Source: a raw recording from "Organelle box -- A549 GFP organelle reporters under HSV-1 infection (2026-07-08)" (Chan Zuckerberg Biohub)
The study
Live A549 human lung adenocarcinoma cells, each well carrying one GFP-tagged organelle marker, were left uninfected or infected with mCherry-tagged herpes simplex virus 1 at MOI 3 and imaged every 3 h on a spinning-disk confocal.

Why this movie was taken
It is one field of the uninfected control (well D1) for the SEC61B marker, one of 18 control fields (wells A1, D1) to set beside 32 infected fields (wells B1, C1). It was not chosen for any event and may be uneventful. Four panels show the same field: top left, GFP-SEC61B (endoplasmic reticulum), a maximum projection that may not span the cells' whole depth; top right, label-free phase, one plane; bottom left, the virus's mCherry channel, one plane; bottom right, Hoechst (DNA), one plane. Scale 0.351 µm per pixel. There are only 7 frames, at 0, 3, 6, 9, 12, 15 and 18 h after virus was added to the infected wells; no virus was added here. Cells can move, divide or detach unseen between frames. Fluorescence is reduced in size and shown at fixed contrast with gamma 0.7; the brightest parts can saturate. Bleaching, drift and focus are uncorrected.

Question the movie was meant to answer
Without virus, do the ER marker, cell shape, nuclei and cell number change over 18 h, and if so how?

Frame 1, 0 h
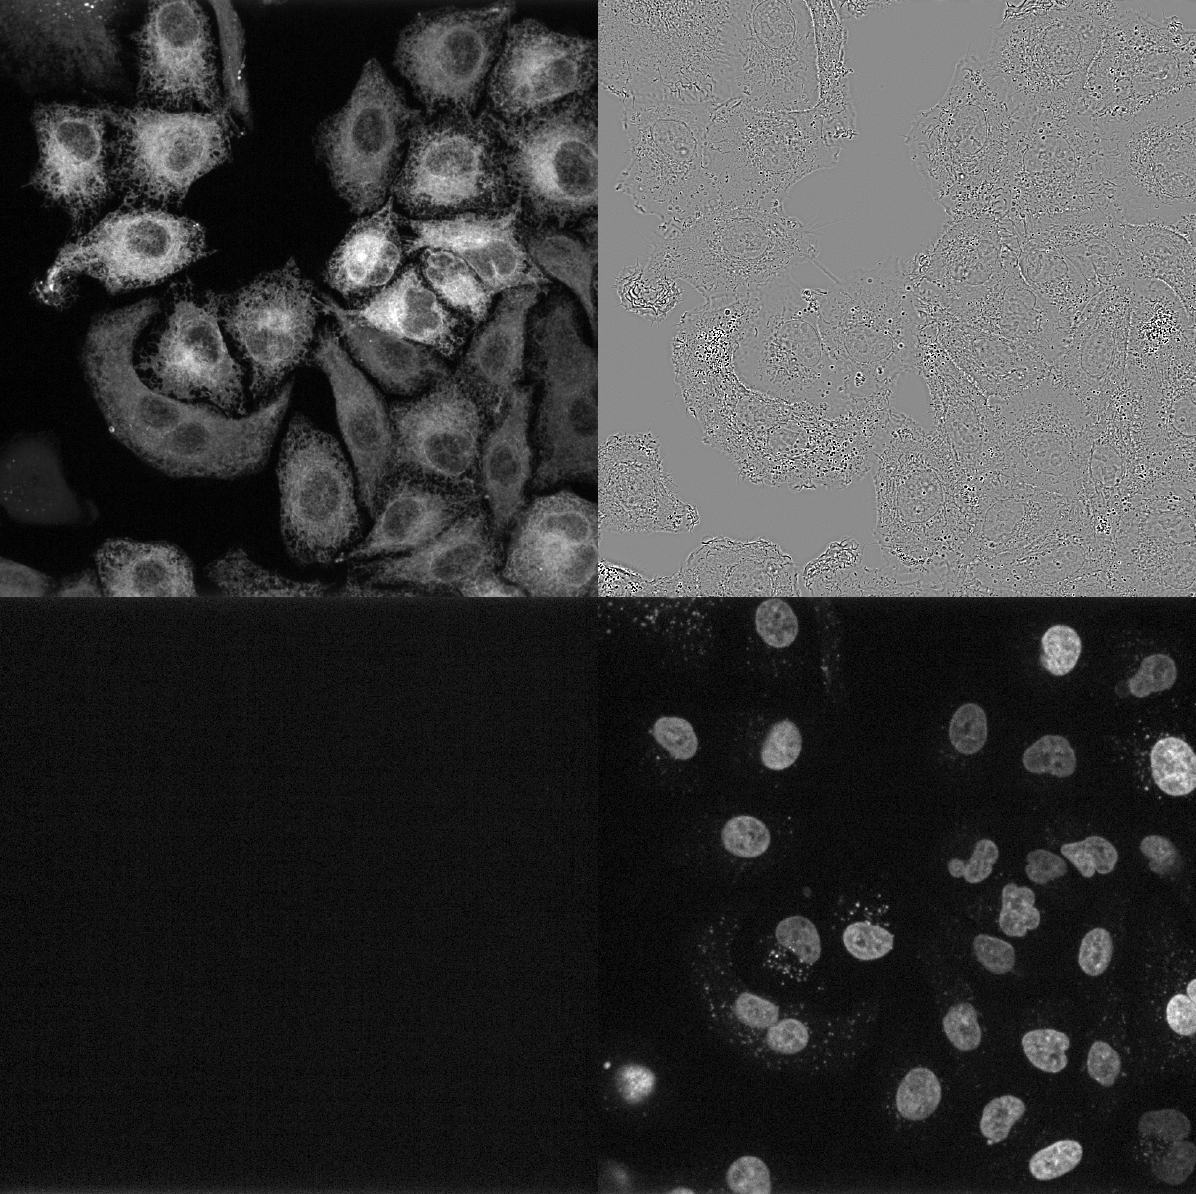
These are A549 lung adenocarcinoma cells, an epithelial line that spreads, crawls and divides on the dish. GFP-SEC61B marks the endoplasmic reticulum (ER): SEC61B is a subunit of the Sec61 channel, through which new secretory and membrane proteins enter the ER. The ER is one continuous membrane, running from the nuclear envelope through dense perinuclear sheets into a peripheral tubule network that microtubules and motors keep remodelling. HSV-1 is known to use this membrane system to make its glycoproteins, so these uninfected cells set the baseline for ordinary growth, movement and ER remodelling.

At 0 h the population looks healthy and subconfluent. Well-spread cells show SEC61B concentrated around the nucleus, a rim at the nuclear envelope and a lacy network at thin edges. Others carry weaker, more even signal, probably from lower expression or thicker cell bodies that blur the network. Roughly thirty nuclei are in interphase, with no clear mitotic figures. Several are lobed, especially in a tight cluster of bright cells, and a crescent-shaped cell wrapped around two neighbours has two nuclei; such irregularity is common in cancer lines. Hoechst-channel specks in some cytoplasms may be dye trapped in lysosomes. The mCherry channel is empty, as expected without virus, and cell-free gaps leave room for spreading.

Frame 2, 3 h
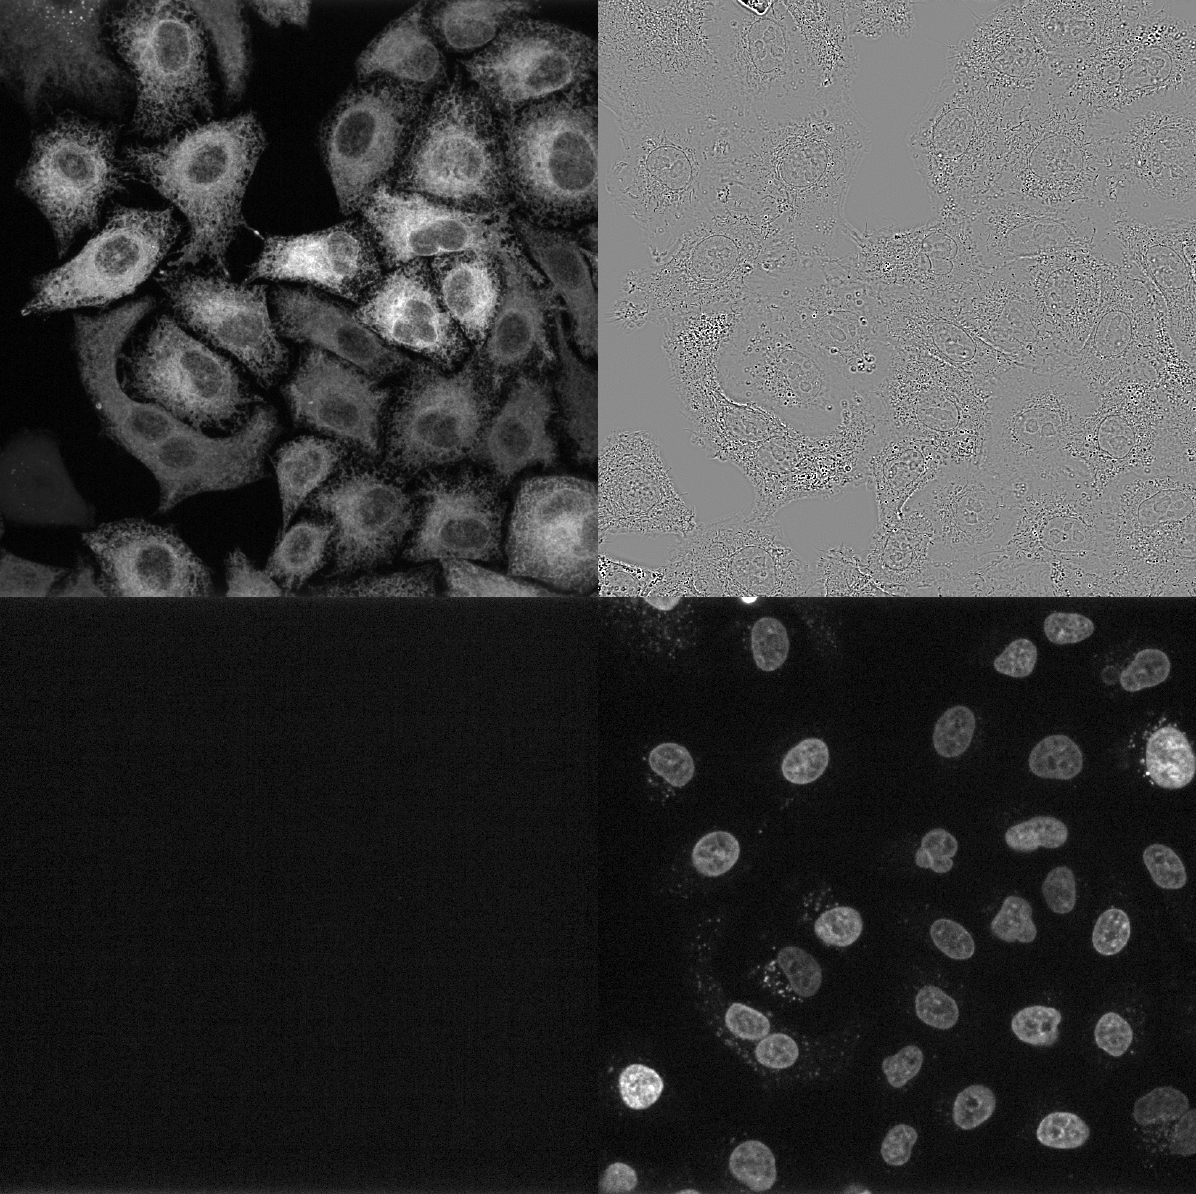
The population is growing and rearranging, as healthy subconfluent A549 cells do. A large oval cell beside the crescent cell is gone, and two small cells with small interphase nuclei now occupy its place. It probably divided between frames, and the daughters have already rebuilt a nuclear envelope rim and a reticular ER. Near the upper edge, a cell with an intensely Hoechst-stained nucleus has likewise given way to two neighbours with dimmer nuclei, probably a second division of a cell with replicated DNA.

Other cells crawl into free space. One bright cell has left the tight cluster and stretched into the gap, its lobed nucleus at the rear and dense SEC61B ahead of it; cells opposite reach toward it, nearly closing the gap. The ER follows each new cell shape, probably drawn along microtubules, without fragmenting. The crescent cell keeps both nuclei, and the mCherry channel stays empty.

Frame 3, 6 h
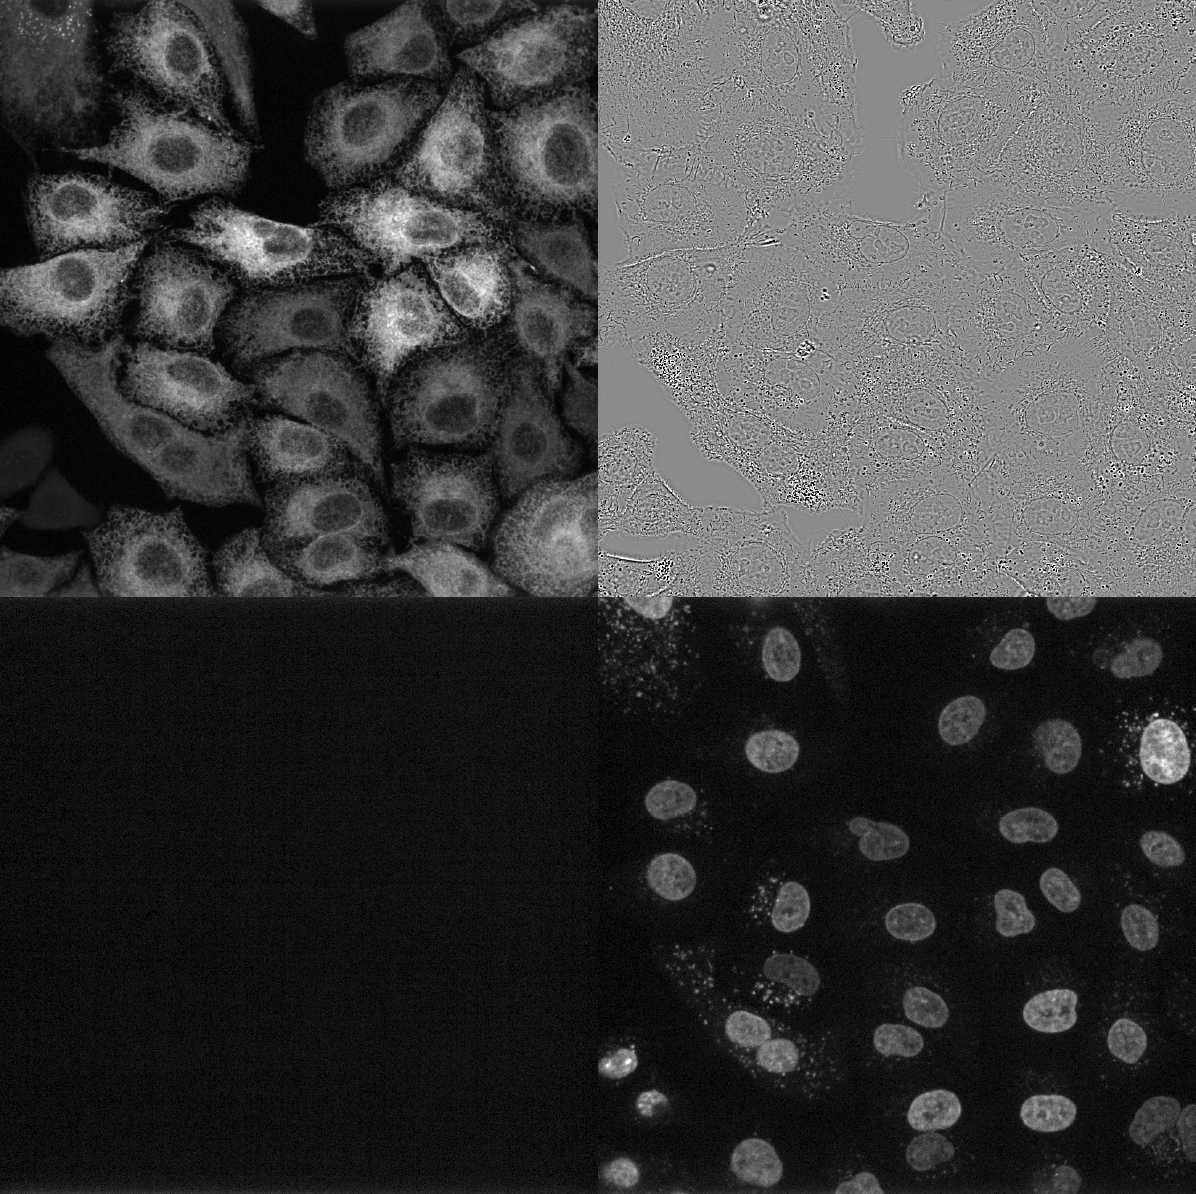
The cells keep dividing, crawling and flattening. The weakly SEC61B-labelled cell beside the lower-left gap, which had a large, strongly Hoechst-stained nucleus, has become two adjacent dim cells with small, bright, clumpy nuclei. It most likely divided between frames, and the chromatin is probably still decondensing in early G1; both daughters are already attached and spread. The earlier pair beside the crescent cell has also spread, with larger nuclei and a wider ER network, as expected of daughters growing after division.

The migrating bright cell has moved roughly another nuclear length into the gap. Its lobed nucleus is no longer at the rear, because a lacy ER network now extends behind it as well as ahead. The crescent cell has straightened into a broad band with both nuclei intact, as one of the neighbours it wrapped moves away. With more thin cytoplasm, many cells show a clearer peripheral ER mesh. mCherry remains empty.

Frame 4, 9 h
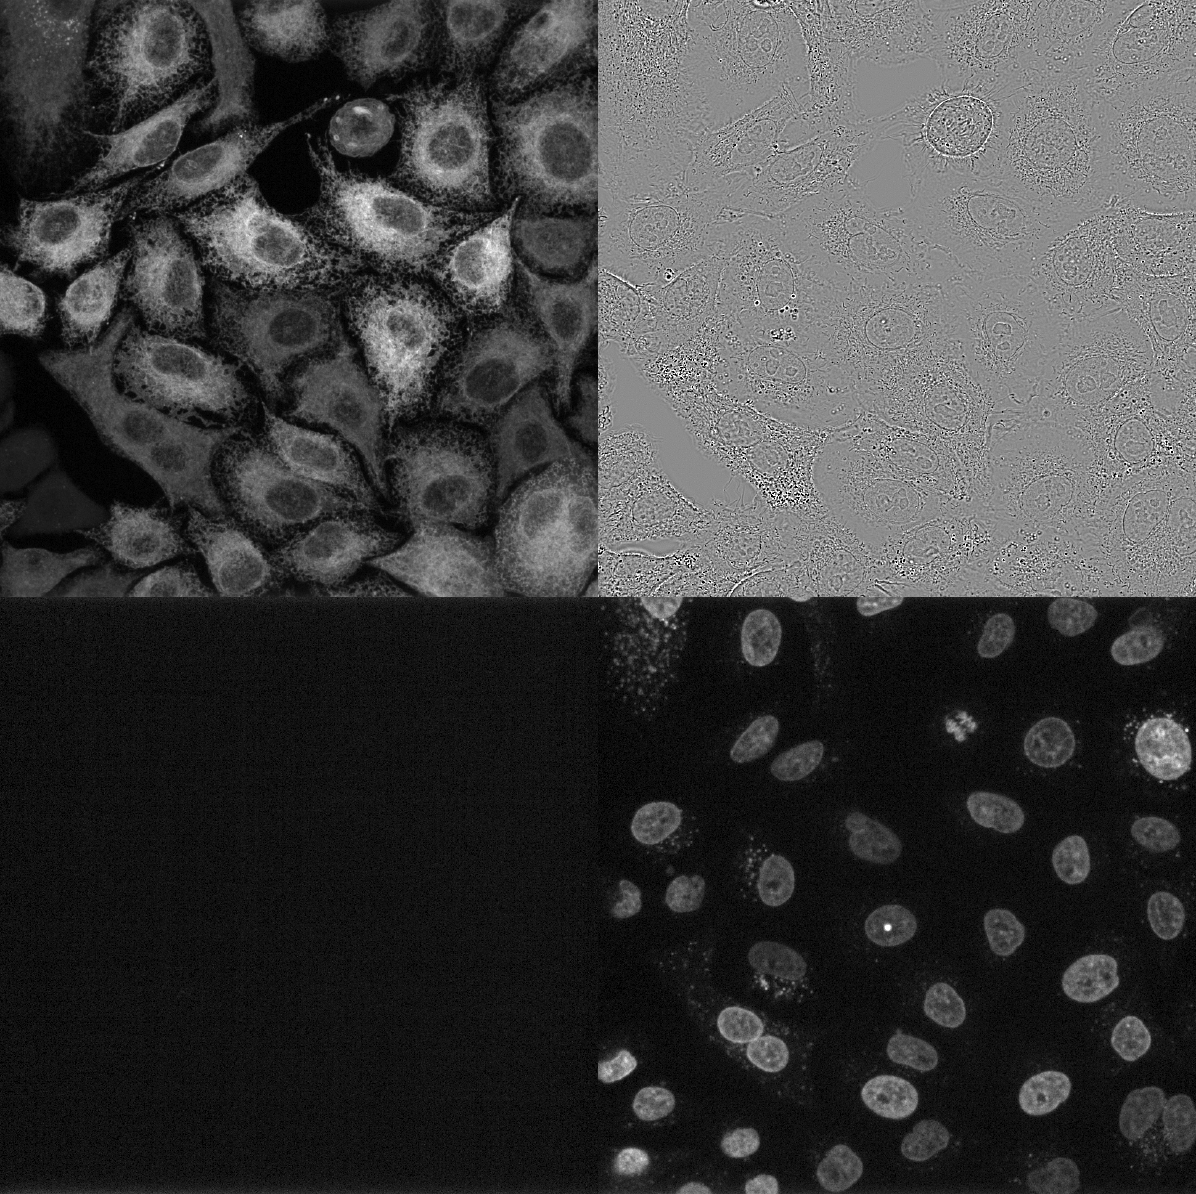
The population is in its busiest stretch of division so far. A cell at the edge of the upper gap has entered mitosis: it has rounded into a ball with spiky retraction fibres, and its chromatin is a compact, irregular clump, probably prometaphase. Its SEC61B fills the ball without a nuclear rim or lacy edge, consistent with envelope breakdown merging nuclear-envelope membrane into the mitotic ER. A few bright SEC61B patches stand out in it, perhaps locally stacked membrane. Rounding probably gives the spindle room.

Three other cells probably divided unseen. Paired small cells replace the bright one at the left edge, paired elongated cells replace the one left of the upper gap, and two small, bright nuclei replace the large one near the lower edge. All show reticular ER, so the network re-forms within the 3 h interval.

One earlier daughter beside the lower-left gap now has a larger, smoother nucleus, supporting G1 decondensation. The migrating bright cell has largely stopped and spread, and its former cluster has loosened. mCherry stays empty.

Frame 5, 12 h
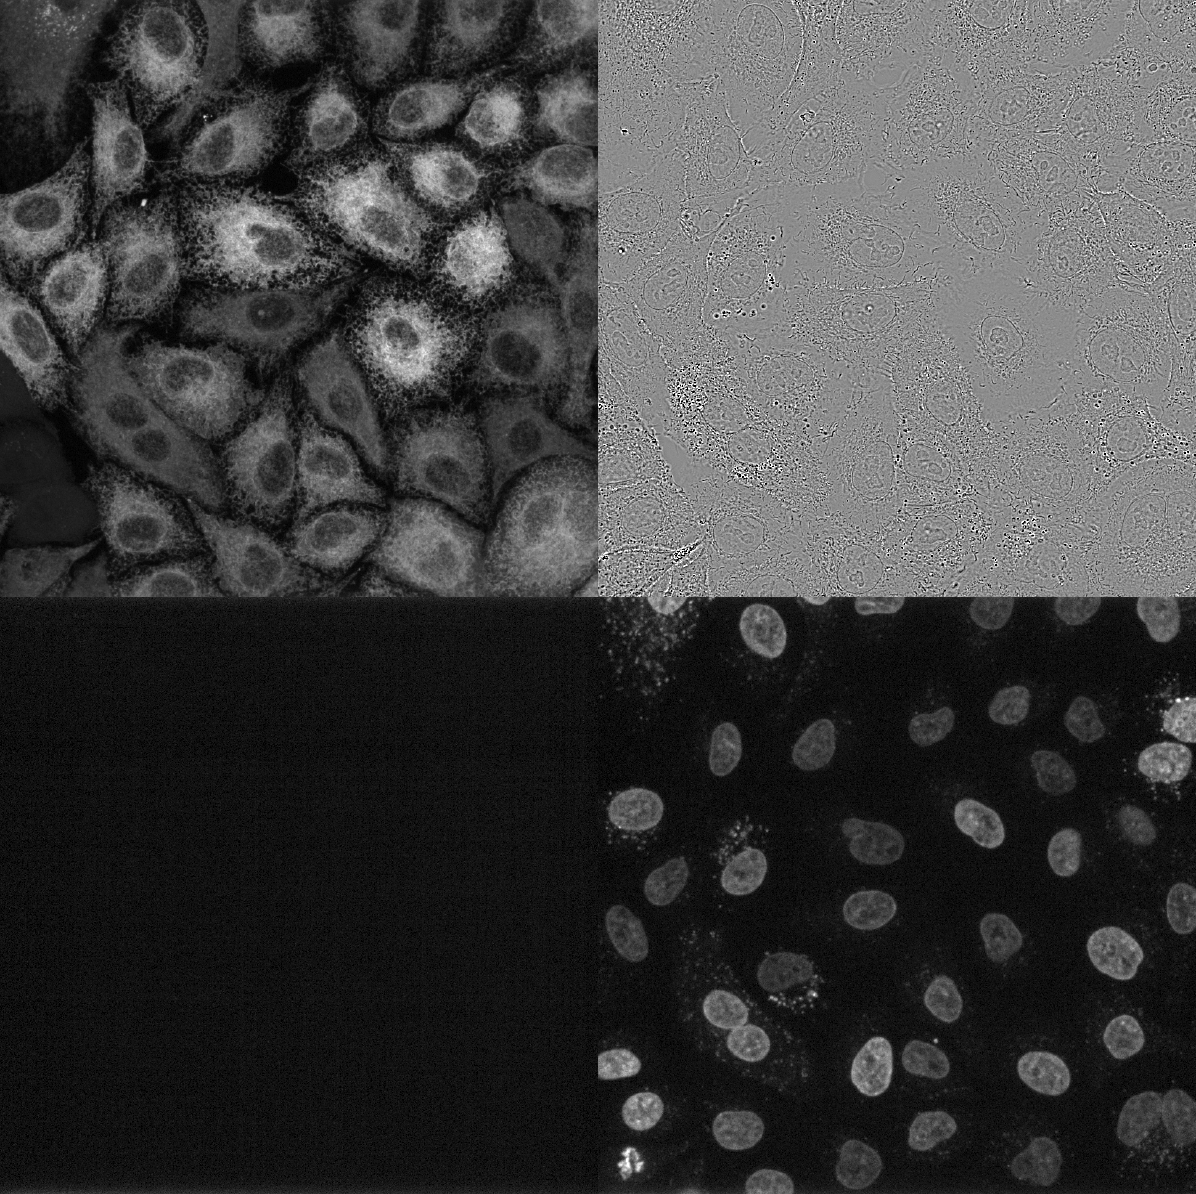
The wave of division continues and pushes the population towards confluence. Where the mitotic cell rounded up at 9 h, two small neighbouring cells now sit with interphase nuclei, nuclear envelope rims and spread reticular ER, so it very probably finished mitosis and its ER left the smooth mitotic state within 3 h. The large interphase cell beside it has been replaced by two brighter small cells, and the big Hoechst-bright nucleus at the right edge by two smaller ones, probably two more divisions unseen between frames.

In the lower-left corner, a nucleus has condensed into an intensely stained, irregular clump. Mitosis is likely, but its cell has not clearly rounded, so chromatin condensation during death is possible.

The 9 h left-edge daughters have spread and their nuclei enlarged, while the pair left of the upper gap has moved apart. That gap is almost filled and the lower-left one is narrowing. Interphase cells keep perinuclear ER and a peripheral mesh; mCherry stays empty.

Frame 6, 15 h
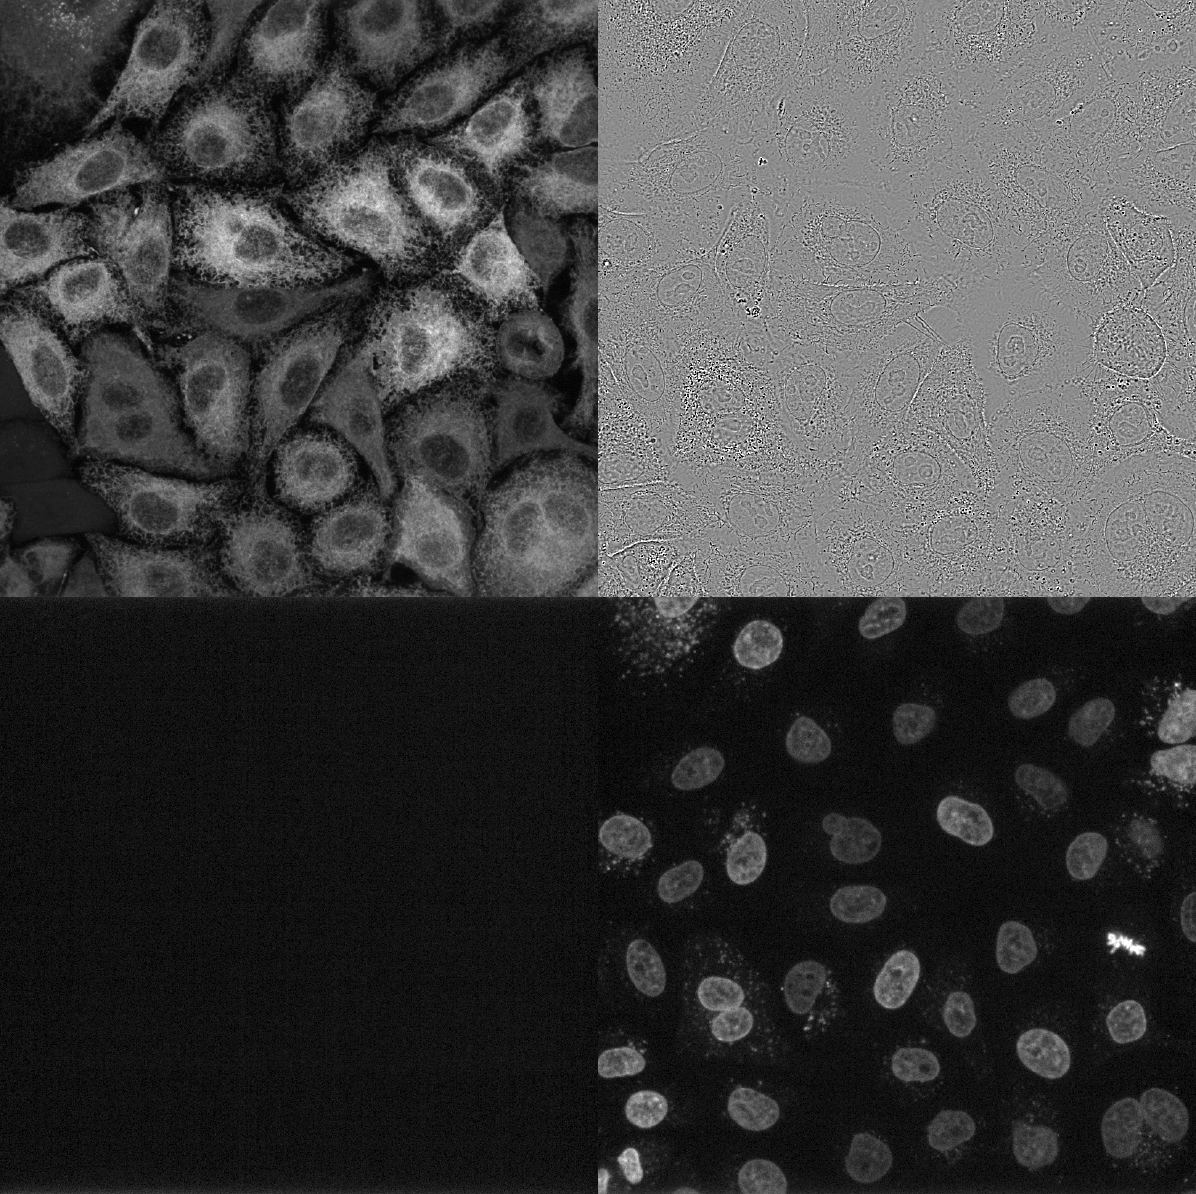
Division continues in a nearly confluent layer. The cell with the large, strongly Hoechst-stained nucleus on the right has rounded up into metaphase, its chromosomes packed into a dense plate seen edge-on. SEC61B surrounds that plate but leaves a dark slot where the chromosomes lie. With no nuclear rim left, this fits mitotic ER being kept off the chromosomes and spindle, as known from other cells.

In the lower-left corner, the condensed clump has given way to a smaller, smooth, bright nucleus with another beside it at the field edge. These are probably daughters, which favours mitosis over the death I left open at 12 h.

Interphase cells keep moving. One with a Hoechst-bright nucleus has slipped upward between neighbours and elongated, while the binucleate crescent cell has shortened with its nuclei pressed together. A small bright 12 h daughter has flattened, now clearly showing its nucleus. Weakly labelled cells fill most of the lower-left gap. Perinuclear and reticular ER persists through these shape changes, and mCherry stays empty.

